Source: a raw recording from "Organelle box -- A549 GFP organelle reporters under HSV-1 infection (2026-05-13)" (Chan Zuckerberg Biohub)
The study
Live A549 human lung adenocarcinoma cells, each well carrying one GFP-tagged organelle marker, are left uninfected or given mCherry-tagged herpes simplex virus 1 (HSV-1) at MOI 3 and imaged every 3 h on a spinning-disk confocal. The collection pairs organelle, label-free, virus and nuclear signals across several markers.

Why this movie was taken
It is one of 16 fields from the infected LAMP1 well, B3; nine uninfected fields come from well A3. It was not chosen for what it shows. Four panels show one field: top left, GFP-LAMP1 (lysosome marker), maximum projection that may not span the full cell depth; top right, label-free phase, one plane; bottom left, the virus's mCherry, which fills infected cells, one plane; bottom right, Hoechst (DNA), one plane. There are 8 frames, at 0, 3, 6, 9, 12, 15, 18 and 21 h after virus was added; 0.352 µm per pixel. Fluorescence is reduced in size, with gamma 0.7 and fixed contrast; the brightest parts can saturate. Bleaching, drift and focus are uncorrected. Cells can move, divide or detach unseen between frames.

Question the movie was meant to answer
Do the LAMP1 signal, cell shape, nuclei and viral mCherry change over 21 h after virus addition, and if so when and in which cells?

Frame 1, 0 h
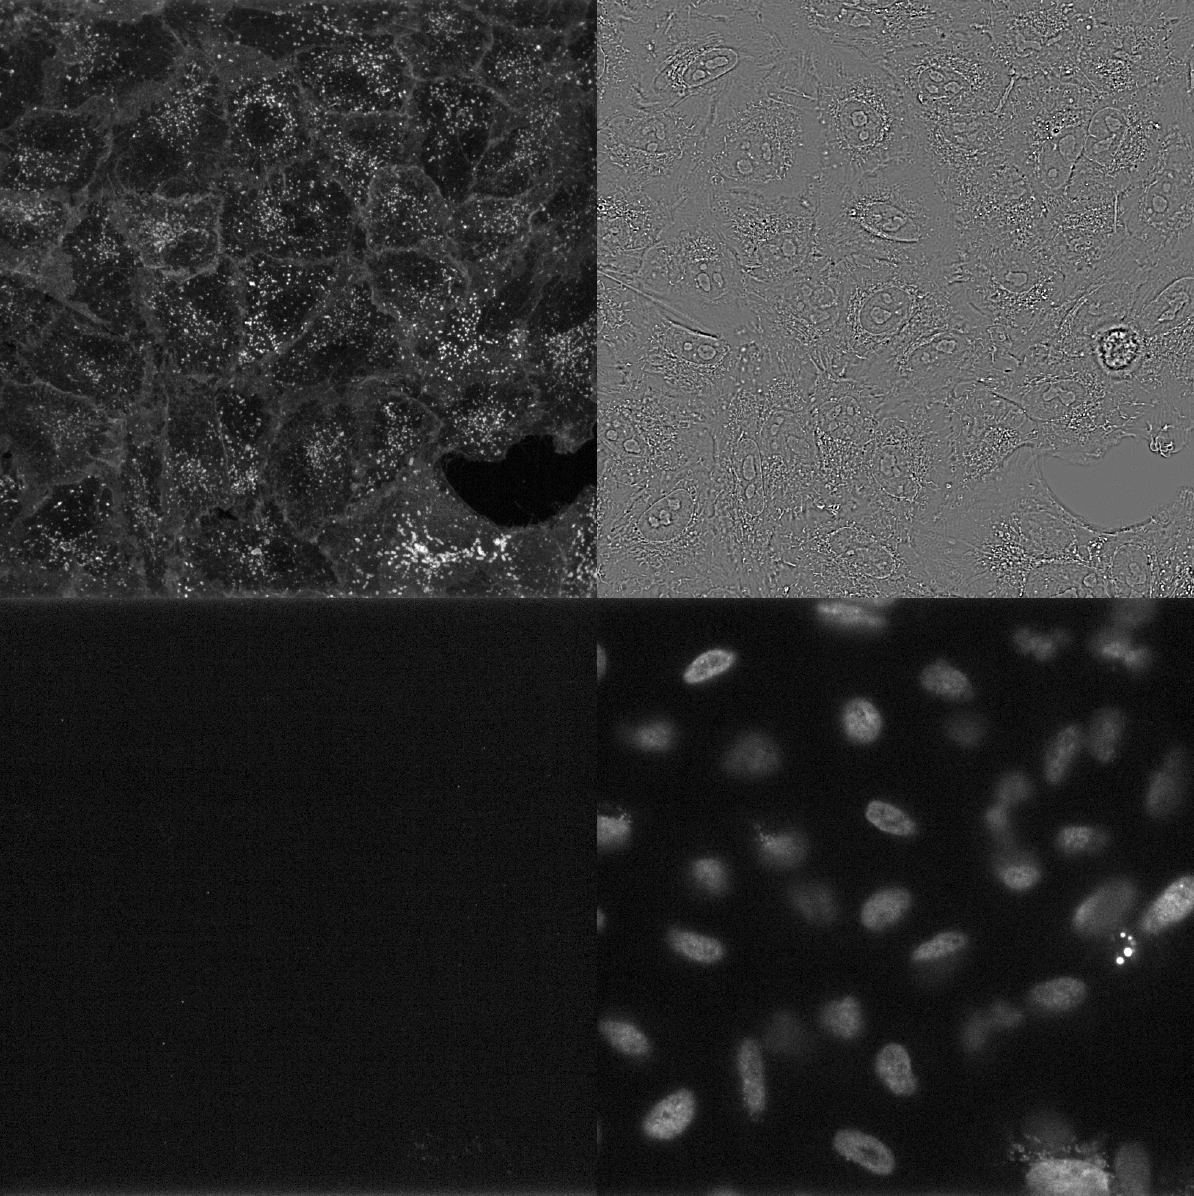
These A549 cells form a nearly confluent epithelial sheet, and GFP-LAMP1 reports their degradative compartment. LAMP1 is a glycoprotein of late endosome and lysosome membranes. Motors carry these organelles along microtubules between the perinuclear region and the periphery, and a little LAMP1 reaches the plasma membrane. Here each cell holds many small separate puncta, often denser near the nucleus, and faint cell outlines fit that surface pool.

HSV-1 is known to deliver its genome to the nucleus, express genes in a cascade and replicate DNA in nuclear compartments that push host chromatin aside, then use host membranes for envelopment and exit. The experiment asks how lysosomes, nuclei and cell shape change as this happens.

At 0 h the cells show no sign of viral expression: mCherry is essentially dark, cells are flat and spread, and most nuclei are smooth ovals with nucleoli visible in phase. One rounded cell with condensed DNA fragments is probably apoptotic, too early to blame on the virus. A large cell beside the gap carries enlarged, clustered LAMP1 bodies; matching grains in Hoechst and, barely, mCherry suggest autofluorescent lysosomal residue, with trapped dye perhaps adding to the Hoechst signal, so those grains should not be read as infection.

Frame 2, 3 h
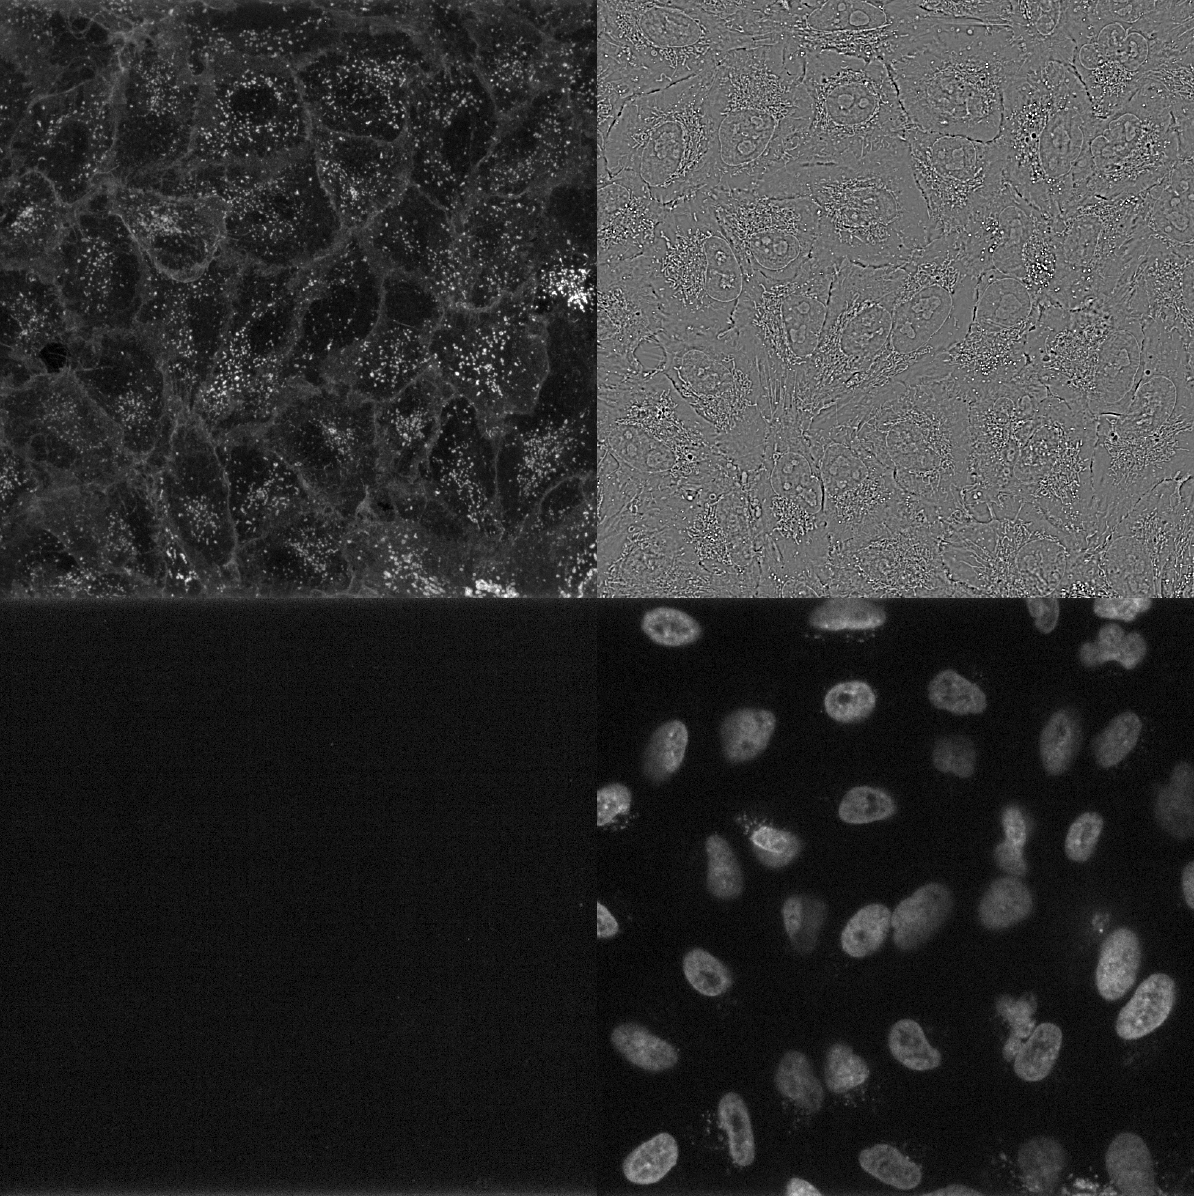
By 3 h the cells still show no detectable viral expression, as mCherry remains dark throughout the sheet. Entry and early viral transcription may already be under way, since reporter protein must be made, mature and accumulate before it shows. Nor does the DNA show clear viral remodelling: nuclei look crisper mainly because of better focus, and their dark holes fit nucleoli, visible in phase. The lobed nuclei were already present, blurred, at 0 h, so they are not a response to infection.

The epithelium is still motile. Cells have covered most of the gap, probably by crawling and spreading, while a small opening lies elsewhere in the sheet. LAMP1 puncta stay separate and scattered, with no sheet-wide clustering or swelling. The cell with enlarged bodies now lies largely at the field edge, probably having moved. The apoptotic cell is gone, leaving faint DNA-positive grains nearby; it may have detached or been engulfed.

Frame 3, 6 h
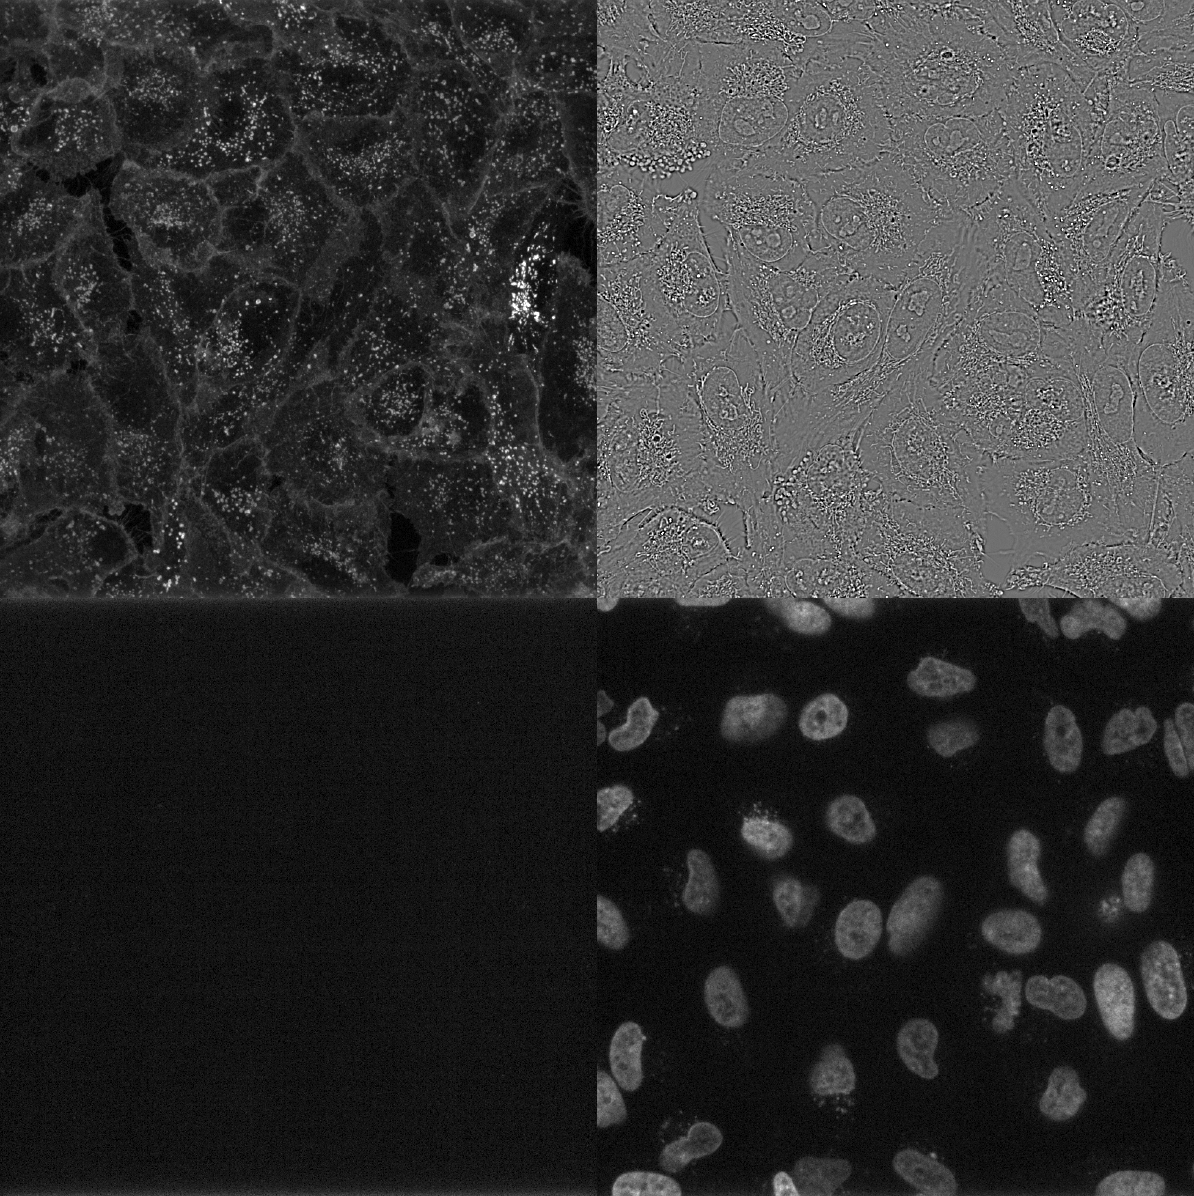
The infected sheet still shows no detectable viral expression at 6 h, since mCherry stays dark in every cell. This does not show the cells are uninfected: virus may have entered and begun early transcription while reporter remains below detection, or expression may be delayed. The nuclei fit that, with nucleoli and textured chromatin kept in most; the lobed and fragmented-looking ones were present before.

The sheet itself is slightly less continuous. Cells have drawn apart at several borders, and thin LAMP1-positive strands crossing some gaps are probably retraction fibres, membrane left attached as the edges withdrew. Beside a gap at the upper left, a cell margin carries rounded beads in phase, perhaps blebs. Such retraction could be early virus-induced loosening of adhesion, but ordinary motility opened and closed gaps earlier. Two uninfected fields and a second infected field were all closing gaps up to this time, so nothing yet separates the two.

Lysosomes remain discrete puncta, somewhat gathered near the nucleus in several cells, without a uniform shift. A cell with bright, crowded LAMP1 bodies now lies fully in view. The Hoechst-positive grains beside it lie mostly off its LAMP1 mass, in a granular body seen in phase, and are more likely remains of the apoptotic cell, perhaps being engulfed.

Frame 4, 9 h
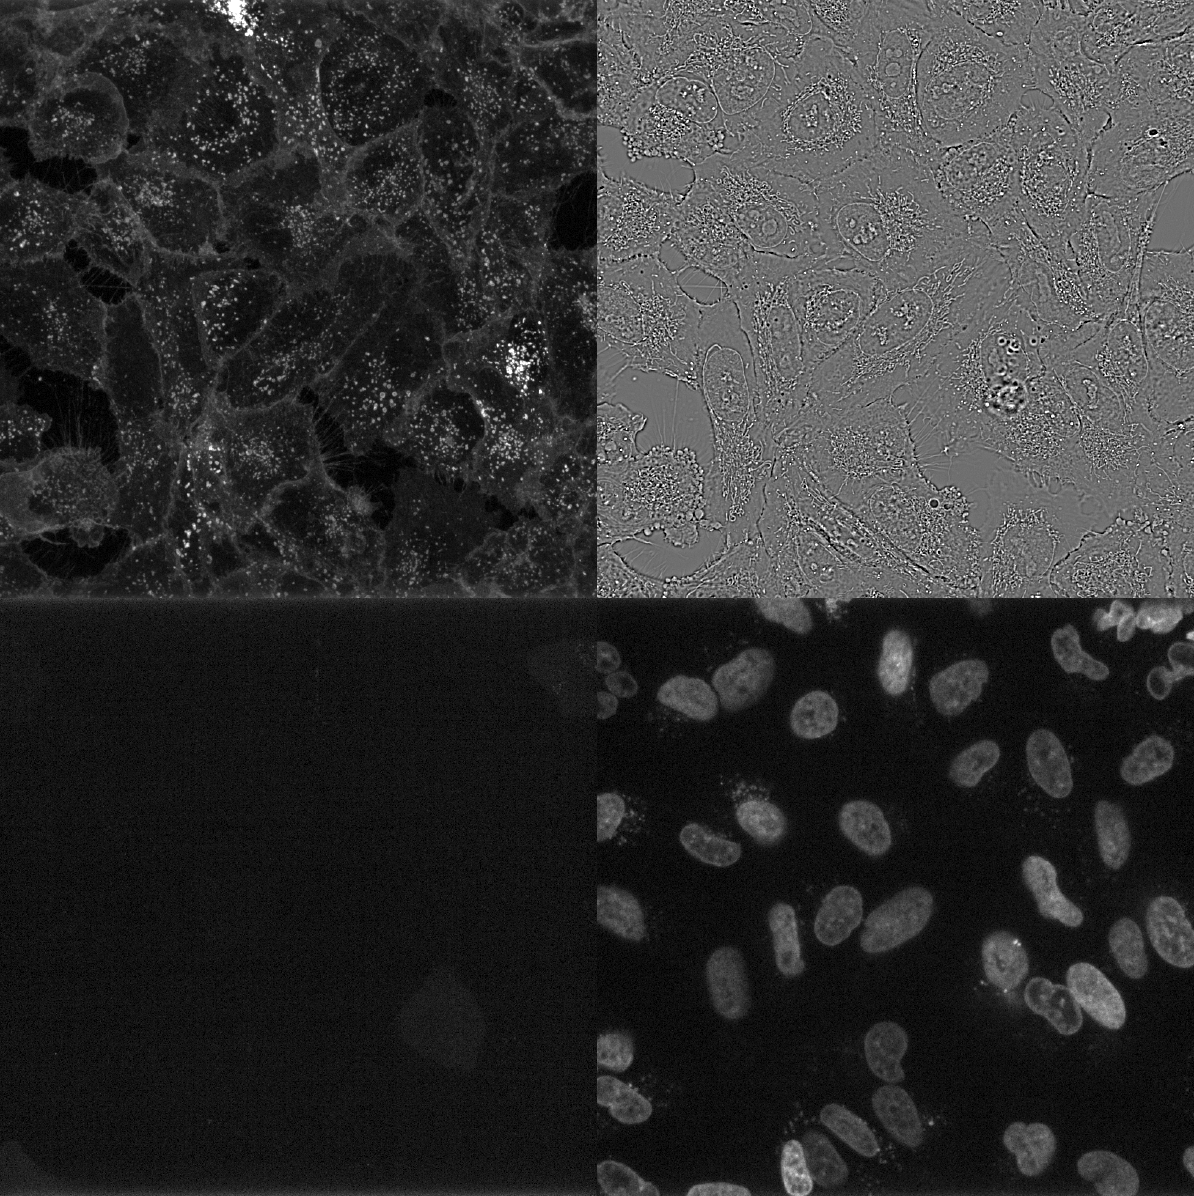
Viral expression first becomes detectable between 6 and 9 h: mCherry now faintly fills one cell beside a gap on the right, another at the upper right and one in the lower-left corner, with a fourth at the upper-left edge at the limit of detection. Infection is therefore advancing unevenly, probably because cells differ in virus dose and in when gene expression starts. In the upper-right cell a few mCherry grains already lie over the nuclei, so some viral protein or aggregate may be nuclear from the outset.

The nuclei of these cells agree: the already lobed nucleus beside the right-hand gap now has a DNA rim around darker interiors, and the upper-right and both left-edge cells have hollow-looking nuclei. This fits replication compartments pushing chromatin aside, although enlarged nucleoli could contribute.

The sheet has retracted further, leaving wider gaps crossed by LAMP1-positive fibres, and a cell at the lower left has contracted with a beaded margin. Many retracting cells lack detectable mCherry, so early viral effects on adhesion and ordinary retraction both remain possible. Lysosomes stay punctate, including in the mCherry-positive cell beside the gap, without consistent redistribution.

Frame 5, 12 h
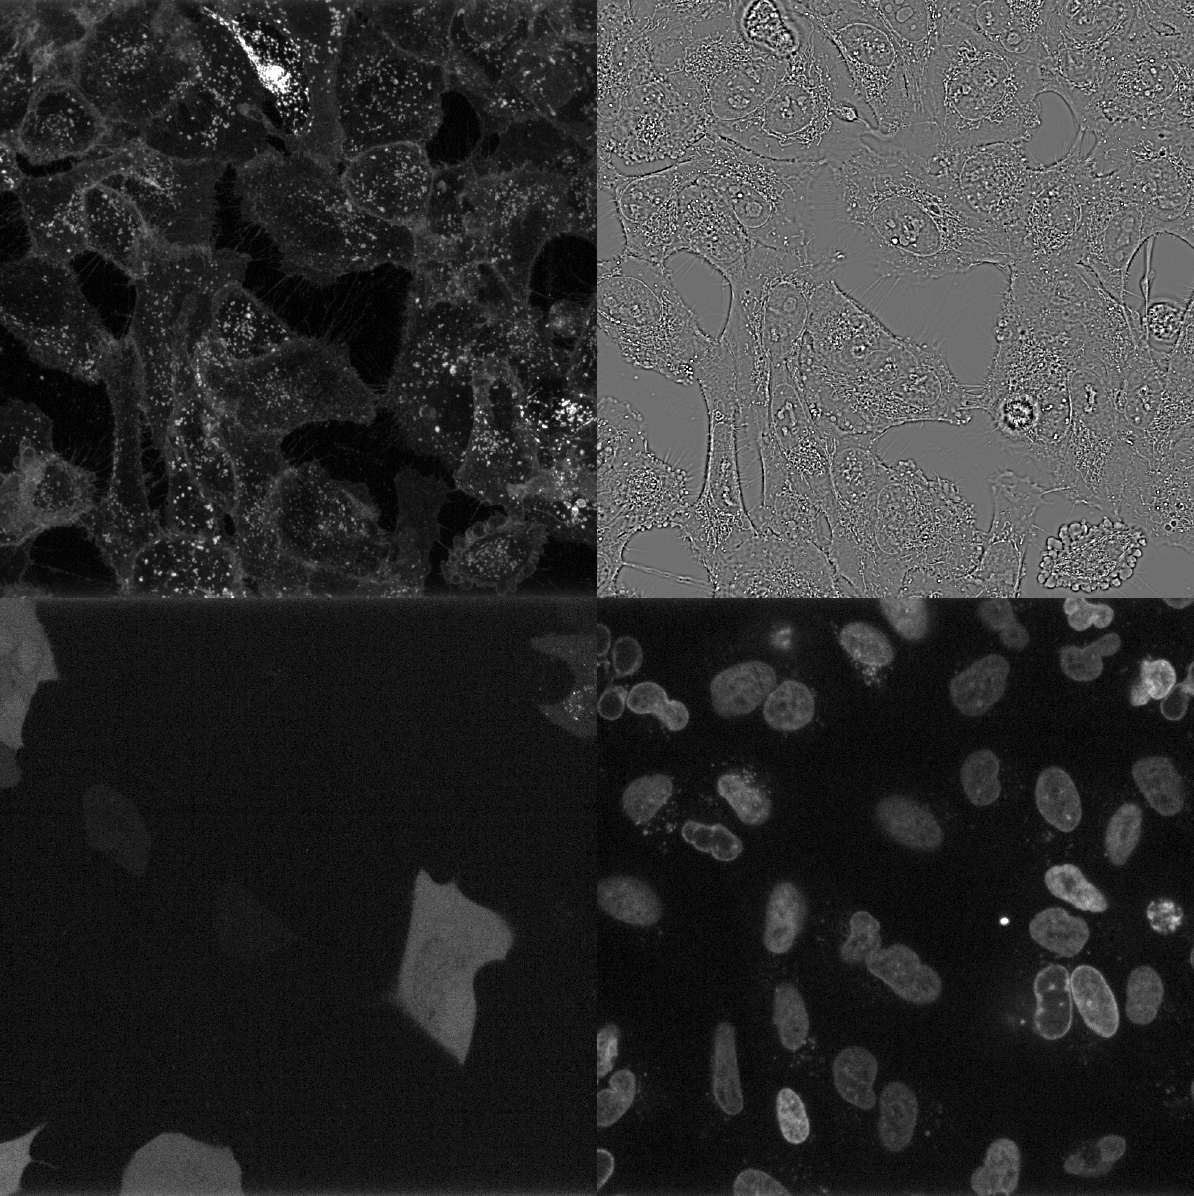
Between 9 and 12 h several cells enter strong viral expression. mCherry rises sharply in the cell beside the right-hand gap, fills cells at both left corners and the lower edge, and appears faintly in two cells further in. The upper-right cell takes a second form: its modest diffuse signal now carries many bright puncta, most of them over the nucleus.

Nuclear remodelling follows. The lobed nucleus of the right-hand cell is now a DNA rim around a dark interior with a few bright clumps, as expected if replication compartments push chromatin outward. A faintly positive cell on the left has changed similarly, so remodelling can be evident while reporter is still low. An adjacent oval nucleus, apparently in an mCherry-negative cell, gains a thinner rim but keeps a filled interior; this could be infection before detectable reporter, or a change unrelated to replication.

The sheet has pulled apart around a large central gap. One mCherry-dark cell is heavily blebbed, and another is rounded with clumped DNA, probably dying, so not all damage tracks reporter. Lysosomes remain punctate in positive cells; the brightest juxtanuclear LAMP1 mass belongs to a dark cell with Hoechst-positive residue.

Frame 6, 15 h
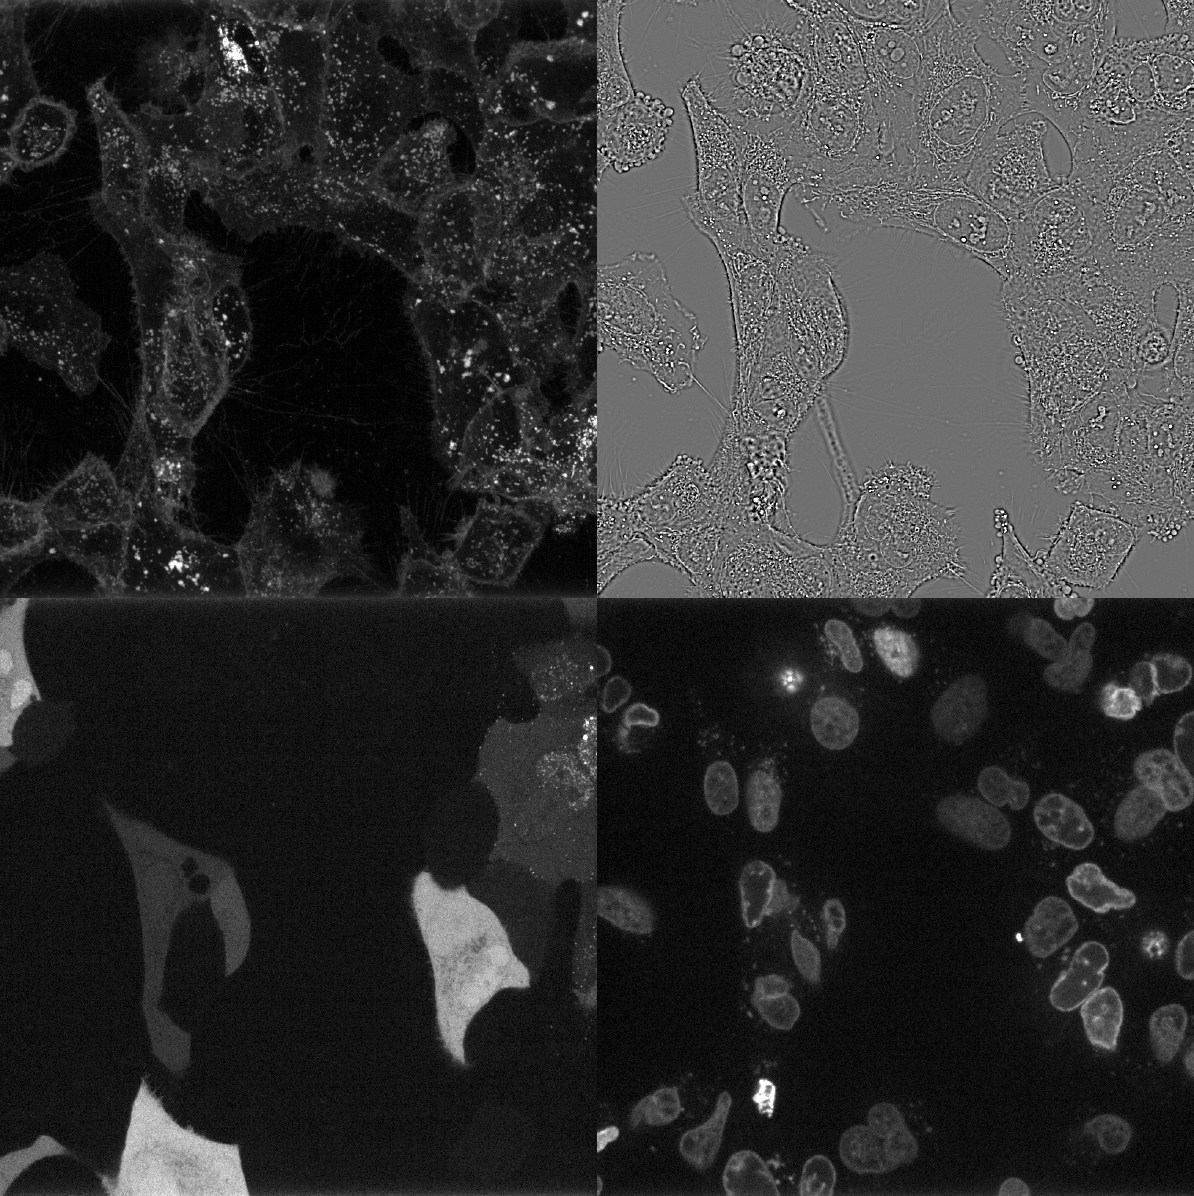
Between 12 and 15 h, infection both deepens and widens, and the sheet opens fastest. mCherry climbs steeply in the earliest expressing cells, beside the right-hand gap and at the lower edge, where it is now slightly stronger in the nucleus than in the cytoplasm. The column of cells left of the central gap and several neighbours on the right become newly or more clearly positive. In a large upper-right cell, mCherry puncta gather over the nuclei, with a few along its border. The staggering still fits different start times within the first infection.

Chromatin is pushed into rims and clumps around dark interiors in more nuclei, including some in cells whose reporter is barely detectable, so remodelling again seems to precede strong mCherry.

Cell-free area grows from about 9% to 24% of the field, leaving bands of cells and fibres. The heavily blebbed lower-right cell has smoothed and now shows faint mCherry, so its blebbing was reversible and came before detectable reporter. The upper-left cell with a long-beaded margin is now rounded, blebbed and faintly positive. One nucleus in the left column is condensed, probably dying.

In the two brightest cells, LAMP1 bodies are larger and more clustered; in the right-hand one their mean outline grows from about 1.5 to 2.5 µm². Cell contraction could crowd them, and Hoechst-positive grains at the lower cluster suggest residue contributes.

